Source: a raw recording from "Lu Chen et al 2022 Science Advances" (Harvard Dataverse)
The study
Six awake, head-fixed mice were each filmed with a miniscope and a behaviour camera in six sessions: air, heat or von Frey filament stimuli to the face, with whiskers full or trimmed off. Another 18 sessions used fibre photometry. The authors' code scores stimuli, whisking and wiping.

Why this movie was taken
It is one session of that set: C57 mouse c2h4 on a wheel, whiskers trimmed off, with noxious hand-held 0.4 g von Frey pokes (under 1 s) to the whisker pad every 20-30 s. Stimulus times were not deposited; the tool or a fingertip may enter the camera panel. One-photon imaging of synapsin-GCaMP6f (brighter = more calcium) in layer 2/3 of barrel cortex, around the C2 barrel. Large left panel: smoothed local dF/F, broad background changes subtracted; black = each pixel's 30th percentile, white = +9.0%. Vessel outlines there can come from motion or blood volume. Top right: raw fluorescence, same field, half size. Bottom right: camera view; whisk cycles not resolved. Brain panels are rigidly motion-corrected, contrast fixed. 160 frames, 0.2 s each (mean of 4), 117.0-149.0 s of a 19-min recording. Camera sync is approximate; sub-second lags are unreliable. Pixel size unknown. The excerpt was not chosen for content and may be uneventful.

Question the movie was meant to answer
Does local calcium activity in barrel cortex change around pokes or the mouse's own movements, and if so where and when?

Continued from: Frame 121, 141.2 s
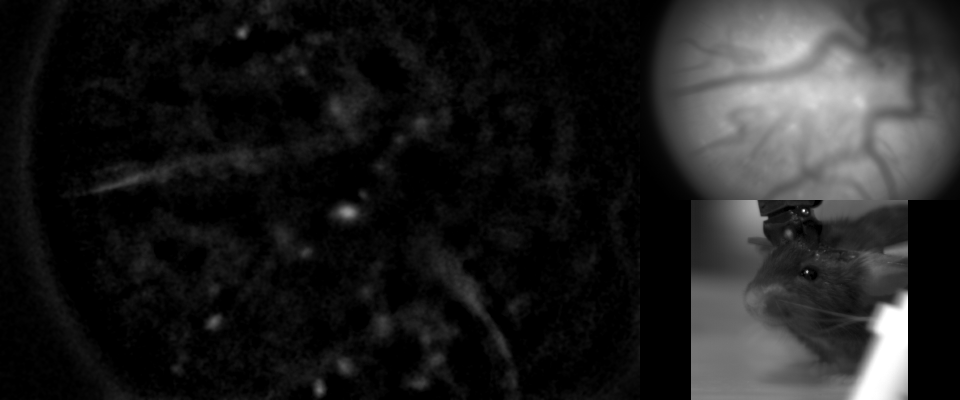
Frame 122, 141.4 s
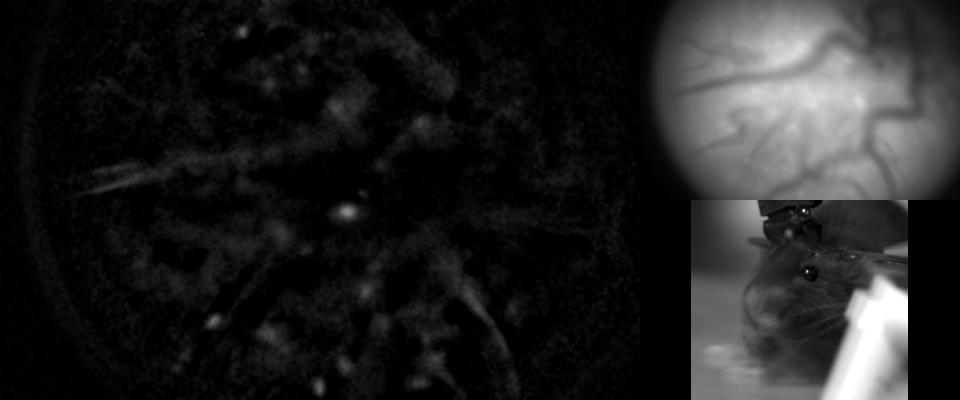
The mouse is now reacting vigorously to the second poke, and the cortex brightens as a whole while its distinct sources hardly change. The filament's holder has advanced toward the cheek and its shaft now arcs in several overlapping positions (each frame averages four exposures). It is therefore bending or sliding at the face, and pad mechanoreceptors and probably nociceptors are being driven. The back rises behind the fixed head, the snout blurs, and a forelimb curves up so that a pale paw lies under the mouth, as beside the snout in the first poke: probably a quick wipe or a swat at the filament. Another paw reaches forward low down.

The strong source near the centre holds steady, as do those near the lower edge, so no abrupt change in their firing is evident. Raw fluorescence, however, has jumped about 7% across the field since 141.0 s, the fastest rise in the movie, and the vessels brighten as much as the tissue. Widespread neuropil calcium could do this, but a focus shift during the lunge could lift vessels and tissue alike. The long vessel's outline splits into paired streaks and new lines appear along the branching vessels, so some brain movement is likely, and faint patches emerging beside the long vessel are uncertain.

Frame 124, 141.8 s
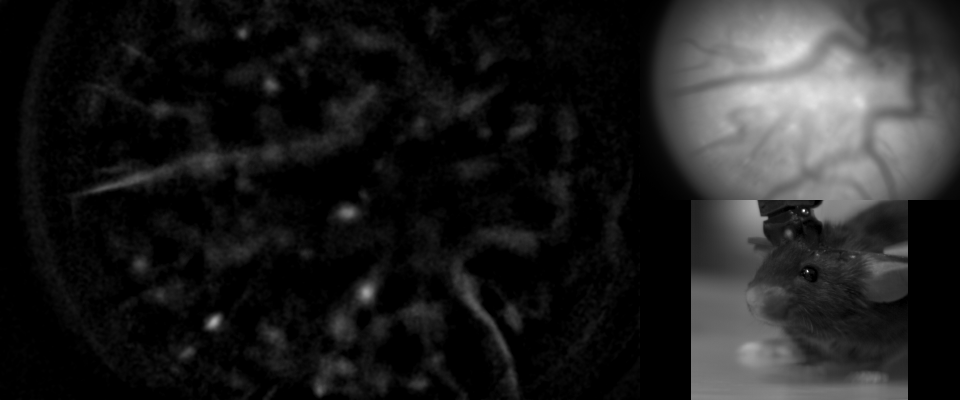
The second poke ends here, and the mouse goes from a lunge into a braced stance while layer 2/3 recruits a few neurons. The filament is gone from the face by 141.6 s and its holder by 141.8 s, so the pad is unloaded. The paw that lay under the mouth at 141.4 s has left the face, one pale paw is held low and forward, the back remains raised and the pinna comes into broad view. A brief wipe followed by bracing fits this better than an immediate start of running.

A source between the strong central one and the branching vessels gains calcium in every frame, and another beyond the long vessel emerges at 141.6 s and persists. The small source below the long vessel that came on with first contact jumps again between 141.6 and 141.8 s. All three probably reflect new spiking, but touch, movement and arousal overlap in time. The central source dims slightly and one near the lower edge fades, so the response among distinct sources is again selective.

Raw fluorescence is now about 9% above its level at 141.0 s over the whole field, vessels included. The long vessel's split outline merges into one bright streak and a branch near the fork lights up, so focus or brain shift probably explains part of this rise; neuropil calcium may explain the rest. The dark outlines that accompanied the first run have not appeared yet.

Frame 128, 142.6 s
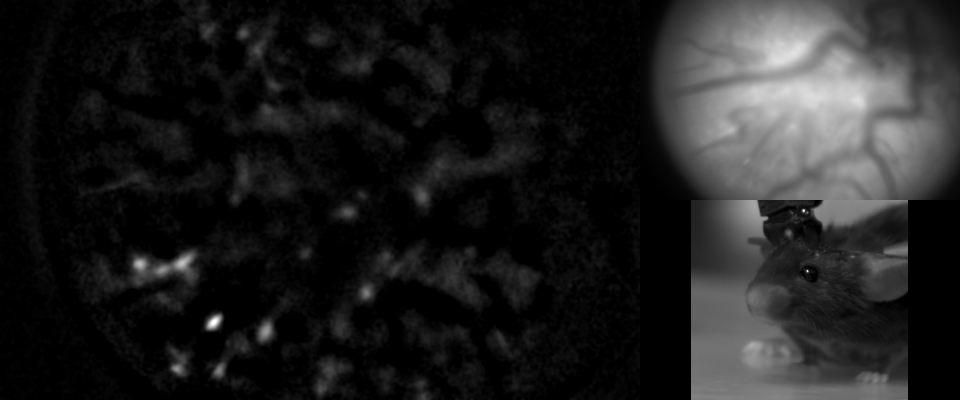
Within about a second of the second poke, distinct layer 2/3 sources mount a stronger but still local response. Below the long vessel, a source near the field's edge gains calcium from about 142.0 s; two neighbours emerge beside it at 142.4 s and are intense by 142.6 s, also visible in raw fluorescence. A small vessel there may shape their outline, but the abrupt local rise suggests neurons or their neuropil spiking in succession. The strongest lower-edge source brightens until about 142.4 s and neighbours build from 142.2 s, while the central source and the recently recruited one toward the branching vessels fade.

Some of these sites had also gained signal within two seconds of the first poke, including the edge source and the strongest lower-edge source, and were weak during the run. That repetition hints at a group tied to the poke or the reaction to it. Late touch-evoked activity, reaction or arousal could each contribute.

The pale forward paw stays in place and sharpens, so the mouse is braced rather than stepping; the pad again looks rounder. Bright vessel outlines give way to dark ones by 142.6 s with haze between, and the large vessels lose more light than the tissue. Dilation or brain shift fits, and occurring without clear running, it favours reaction or arousal over stepping itself.

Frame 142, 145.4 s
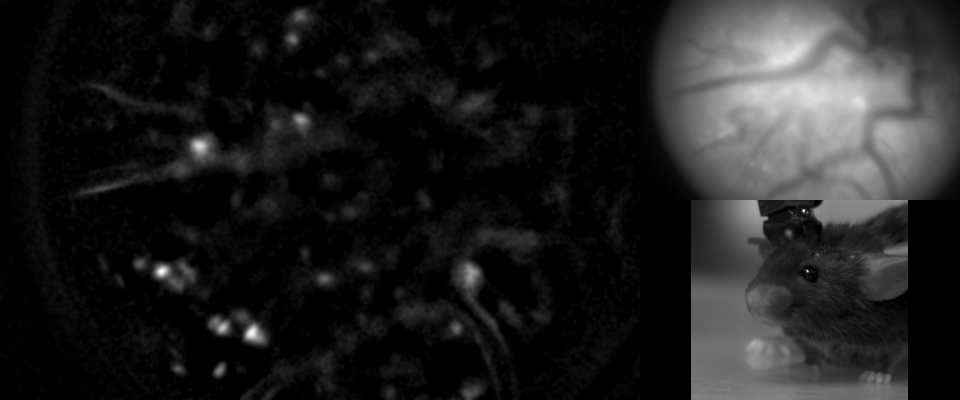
Layer 2/3 outlasts the second poke with another relay of local firing while the mouse stays braced, paws in place and no filament or face wipe visible. Near the field's edge, the cluster keeps gaining calcium until about 143.6 s, two seconds after contact, and separates into several cores. It then fades slowly, with one core outlasting the rest. That slow fade suggests firing tapered across several neurons.

The strongest lower-edge source dims as a second one comes on against it from 143.6 s, making a close pair. A nearby source active at 142.8 s has faded by 144.0 s, and a separate one beside it switches on abruptly by 145.2 s and becomes the brightest there, so adjacent neurons are probably taking turns. These two also fired one after the other during the run. A source beside the long vessel builds from 144.0 s, and one at the head of a branching vessel rises from about 143.2 s and holds. Such late, staggered onsets fit lingering arousal or internally generated activity better than direct touch.

The vessels are darkest near 143.0 s, then turn bright-edged by 145.4 s. The dark phase is briefer and the widening of the long vessel smaller than after the first poke, consistent with the run having added to dilation, though brain shift may contribute.

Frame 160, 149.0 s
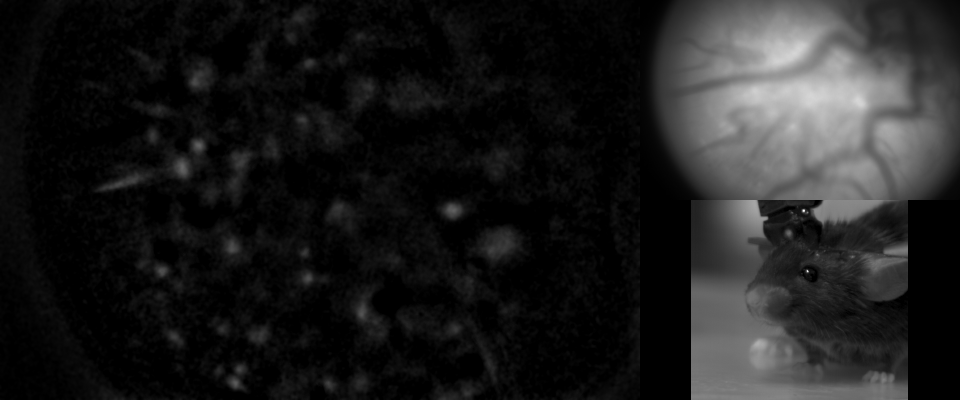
Layer 2/3 is settling back to sparse, weak activity about seven seconds after the second poke, while the mouse stays nearly still with its paws in place and no filament in view. The lower-edge pair and the outlasting core of the cluster dim steadily over about three seconds, too slow for GCaMP6f decay alone, so their firing probably tapered. Beside the long vessel, the leading source fades as its neighbour rises by 146.0–146.6 s, then both weaken. Small sources near the lower edge join by 146.6 s, and others appear farther inward from 147.2 s. A compact source between the field's centre and the branching vessels emerges at 147.8 s and persists. The trunk shifts slightly at 146.6 and 147.2 s without any touch, so internally generated activity is the likeliest drive for most of these, though small movements may contribute and whisking remains unresolved.

The vessel outlines fade by 147.2 s, return at 147.8 s and fade again, suggesting small brain or focus shifts or swings in blood volume. The round source at the head of a branching vessel fades from 146.0 s and does not recover when the outlines return, so its build-up by 145.4 s was more likely calcium than an optical effect.

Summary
Touch and noxious signals from the whisker pad reach layer 2/3 through brainstem and thalamus, where they meet motor and arousal input. GCaMP6f reports the resulting calcium, blending spikes over time. Activity began sparse (117.0 s). One source was already surging at 120.4 s, before the first filament reached the pad at about 121.4 s. The filament buckled at 122.6–122.8 s and was gone by 123.0 s, with only a few distinct sources joining. The mouse then ran, and by 125–127 s many groups were active, replacing one another over seconds. It stopped by about 128.9 s, yet new sources kept rising until about 133 s before activity thinned by 137.1 s. A second poke (about 140.4–141.4 s) triggered a lunge and bracing without a sustained run. A local cluster built from 142.0 to 143.6 s, then faded, leaving sparse activity at 149.0 s. At both pokes a forepaw rose to the snout (122.8 and 141.4 s), probably a brief wipe or swat. Raw fluorescence jumped across the field at the same moments. Vessel-shaped changes probably mix blood volume, focus and uneven brightening of tissue.

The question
The movie answers partly. Local calcium activity does change around both events. During contact few distinct sources change (122.2–122.8 and 140.4–141.4 s). The larger changes come later: across much of the field during running (125–128 s), as running is known to raise layer 2/3 activity (PMC6565743), and in a cluster below the long vessel, near the field's edge, after the second poke (142.0–143.6 s). Turnover continued at rest (129.3–133.1 s), so neither contact nor stepping is always needed. With two pokes, each followed by movement, touch, nociception, locomotion and arousal cannot be separated; whisking is unresolved. The local view removes uniform changes, and the raw view does show them: the field brightened about 5% at 122.4–123.0 s and 9% at 141.0–141.8 s. Two other mice with trimmed whiskers brightened similarly around forceful contact, though one fluctuated nearly as much at other times. Widespread neuropil calcium is possible, but so are focus shifts and blood absorption, which alone can raise calcium-insensitive GFP signal about 1% at locomotion onset (PMC12119086).

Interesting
1. Recruitment outlasts its triggers. It peaked seconds after the first poke and continued after running stopped. This could mean lingering arousal or recurrent cortical activity. Moderately sure of the timing, unsure of the cause. Test with many pokes, pupil and wheel tracking, spontaneous runs and sham approaches.

2. Some sites respond after both pokes. Of 19 sites that gained signal within about two seconds of the second buckling, 13 had also gained after the first; chance would give about 7. Several, including one below the long vessel that switched on as the second filament touched (140.1–140.4 s), were weak during the run. They may belong to a poke- or wipe-related ensemble. Fairly sure of the locations, less sure of the cause with two pokes and neighbouring sites not independent. Test by extracting cells across the full session, then confirming them with two-photon imaging.

3. The long vessel widened by about 15% by 124.9 s, after the first poke and early in the run, and was narrow again by 128.5 s while the mouse still ran; after the second poke it widened less. The reaction or arousal may start dilation and locomotion add to it, but running did not hold it. Low to moderate confidence, because tissue brightness and focus affect the measured width. Test with labelled plasma, vessel diameter measurements and a calcium-independent reference channel.

